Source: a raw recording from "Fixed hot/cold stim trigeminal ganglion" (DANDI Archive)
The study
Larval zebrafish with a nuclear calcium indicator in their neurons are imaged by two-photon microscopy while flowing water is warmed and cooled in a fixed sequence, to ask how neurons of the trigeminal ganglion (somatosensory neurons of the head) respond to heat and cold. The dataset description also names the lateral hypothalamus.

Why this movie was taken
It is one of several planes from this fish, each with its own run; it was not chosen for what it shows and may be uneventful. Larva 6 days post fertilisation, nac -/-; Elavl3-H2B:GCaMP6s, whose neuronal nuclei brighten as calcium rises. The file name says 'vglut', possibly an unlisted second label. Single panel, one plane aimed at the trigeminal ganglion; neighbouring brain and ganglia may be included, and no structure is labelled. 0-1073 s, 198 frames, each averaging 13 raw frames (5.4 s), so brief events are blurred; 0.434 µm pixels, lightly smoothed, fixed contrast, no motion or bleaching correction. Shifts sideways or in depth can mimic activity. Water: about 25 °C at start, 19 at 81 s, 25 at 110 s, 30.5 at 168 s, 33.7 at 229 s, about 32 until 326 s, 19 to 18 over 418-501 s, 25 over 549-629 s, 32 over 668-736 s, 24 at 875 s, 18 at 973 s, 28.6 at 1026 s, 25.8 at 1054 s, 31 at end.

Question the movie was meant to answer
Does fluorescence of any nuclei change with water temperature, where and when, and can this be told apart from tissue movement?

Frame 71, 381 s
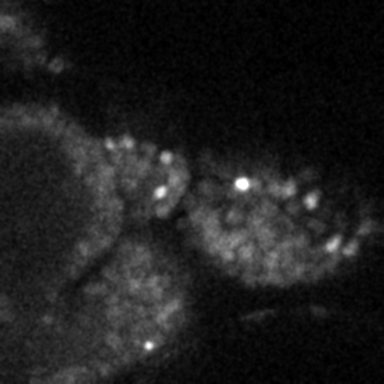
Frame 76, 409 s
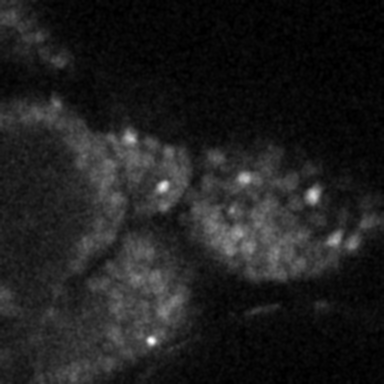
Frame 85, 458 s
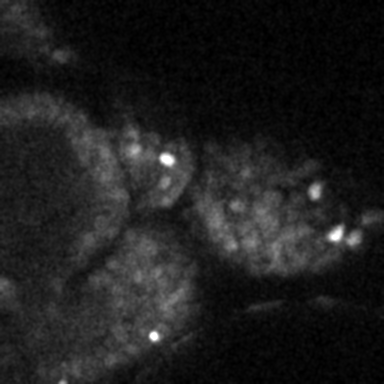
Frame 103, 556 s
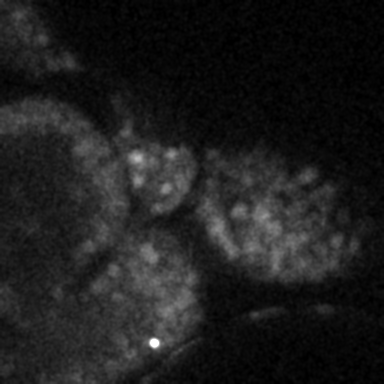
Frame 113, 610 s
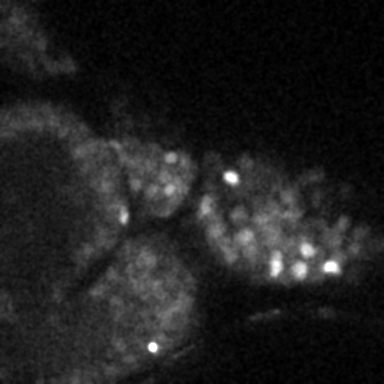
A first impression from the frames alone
A sustained cold-active neuron that reports cooling from a recent warm baseline, with near-immediate shut-off on rewarming. Seen: this neuron is bright at 365-496 s and 784-975 s. It begins to fall when the water has rewarmed by less than about 1 °C, is dark at 25 °C after rewarming, and was not strongly active in the first cooling (60 s, about 21 °C and still falling). A position control supports real activity: at 490 and 517 s the field sits at almost the same place, judged by the brilliant nucleus in the lower cluster, yet the neuron is bright in one frame and lost in the other. Known: cold receptors commonly carry dynamic and static components. Inference: the cell holds activity for more than 100 s but its set point depends on thermal history. It turns on at 26-29 °C after a 32 °C plateau and is off at 18-19 °C once the direction reverses. Active inhibition by warming, or a channel with strong hysteresis, would fit better than a fixed threshold. The slow nuclear indicator makes such a prompt fall more striking.

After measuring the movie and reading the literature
Fish cold neuron responds relative to recent temperature
One nerve cell in a larval zebrafish's head ganglion stays active for minutes as water cools from warm and goes quiet soon after rewarming starts, so the same temperature can find it on or off, as expected of a cold receptor that adapts to recent temperature.

Two tests the mechanism needs could not be run: stepping to one temperature from above and below with long holds, and a calcium-independent label. The cause therefore stays untested, and one held-out test came out weakly: the preferred model, fitted on the first half, explains only 0.33-0.39 of the second.

What is seen is solid for one neuron in one larva. Its nucleus rose from about 12 units to 100-165 in both coolings from 32 C and fell in both rewarmings, with half gone at 18.7 C and 20.7 C. The first cooling gave only 26-30. Averaging over 5.4 s and an unknown thermometer position mean that 'immediate' should read 'within one to three frames'.

It is not motion. Frames before and after each shut-off differ by 0.4 px or less with unchanged neighbours. In 12 of 12 position-matched pairs at about 24-25 C the cell reads 12-19 after rising from cold and 73-86 after falling from warm.

A fixed threshold fails (R2 0.37; left-out 0.12 and 0.00), so the reader is right that activity depends on thermal history. The step to active inhibition or a hysteretic channel is not supported: ordinary adaptation with a time constant near one minute reaches 0.77-0.78, and adding a rate term lowers left-out prediction. A cold-adapted start predicts the weak first cooling from data that excluded it (23, observed 30), and 4 of 4 cold cells here prefer such a start. But nothing records that state, a 31 C start fits poorly, and fish 42 cells were active from the start. Absolute temperature plus cooling rate does as well or better for some neighbours. The slow rise on the 32 C plateaus is unexplained.

How general? All 5 cold cells in this plane show the 24-26 C asymmetry, and 19 of 36 spots over all movies pass, an upper bound. Only 2 of 36 also show the prompt shut-off and weak first cooling, both in fish 48. I claim no cell class.

Nearest known, opened: mouse corneal cold endings fire on cooling, fall silent on reheating and show hysteresis from slow desensitisation (PMC4591370). What is left as new is one example in a larval zebrafish ganglion; the source paper was not available to check.

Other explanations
1. Active inhibition by warming, or a hysteretic channel. For: two abrupt falls after about 0.4-2.4 C of rewarming; neighbours fall more slowly at the first rewarming. Against: a warming gate or rate term adds about 0.01 R2, and adaptation plus rate predicts left-out data worse than adaptation alone (0.16-0.28 vs 0.33-0.39; 0.40-0.41 vs 0.54). No bistable model was fitted and no stimulus separates it. About 0.15.

2. Fixed threshold with indicator or thermal lag: R2 0.37; left-out 0.12 and 0.00. Below 0.02.

3. Depth or sideways movement: position-matched contrasts in 12 of 12 pairs and both shut-offs argue against; no calcium-independent label exists, so depth is judged only from neighbours. About 0.03 for the main events.

4. Absolute temperature plus cooling rate: 0.72 for the target with parameters at bounds; 0.82 versus 0.80 for neighbour 371,229, so it beats adaptation there, and early fits also favoured rate terms for C335 and D353. Not tested on left-out data. About 0.12.

5. Thermometer not matching skin temperature (sensor site unknown): could produce apparent near-zero delay, not the 80 s difference at 24-25 C. It limits the word 'immediate'.

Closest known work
Nearest, opened at passages: PMC4591370, mouse corneal cold nerve endings and TRPM8 model. Same: firing on cooling, silence on reheating, hysteresis from slow desensitisation. Differs: mammal, nerve endings, spikes, decline to a new static level; here calcium in a larval zebrafish ganglion nucleus, high for 80 s or more. Left as new: only the example in this animal and preparation.

PMC4843090 (opened at passages): insect cold receptors excited by cooling, inhibited by warming; different animal.

PMC12151342 (opened for keyword passages): zebrafish thermal encoding; only a reference list matched 'cold' and the other terms.

PMC2683941 (opened for keywords): TRPM8 in frogs, mammals, birds; no fish match.

PMC6397562, PMC5492152, PMC9946826, PMC12165694: abstract openings only; mouse and fly cold cells.

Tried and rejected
Whole-field registration replaced by ganglion registration (up to 3 px different); first attempt failed on a library argument. Short fits superseded for the target. Two-time-constant adaptation gave no real gain (0.870 vs 0.864). Template-correlation cell search admitted dim position-coupled nuclei; replaced by template-free searches and a uniform count. Earlier looser wording that three neighbours share the behaviour is narrowed: they share the 24-26 C asymmetry, not the prompt shut-off (1 of 5). A warm prior state (31 C, as at the end of a run) fits poorly (0.54), which counts against the model if the fish had just been warm.

RAW DATA HANDLING: each frame averages 13 raw frames, so timing is good to about 5 s and sharpness of fall is limited by averaging and indicator. Saturation 0.03% of pixels may cap peaks; fixed contrast, no excerpting beyond 2 raw frames. Projection is none (single plane). None of these could create the contrast at 24-26 C.

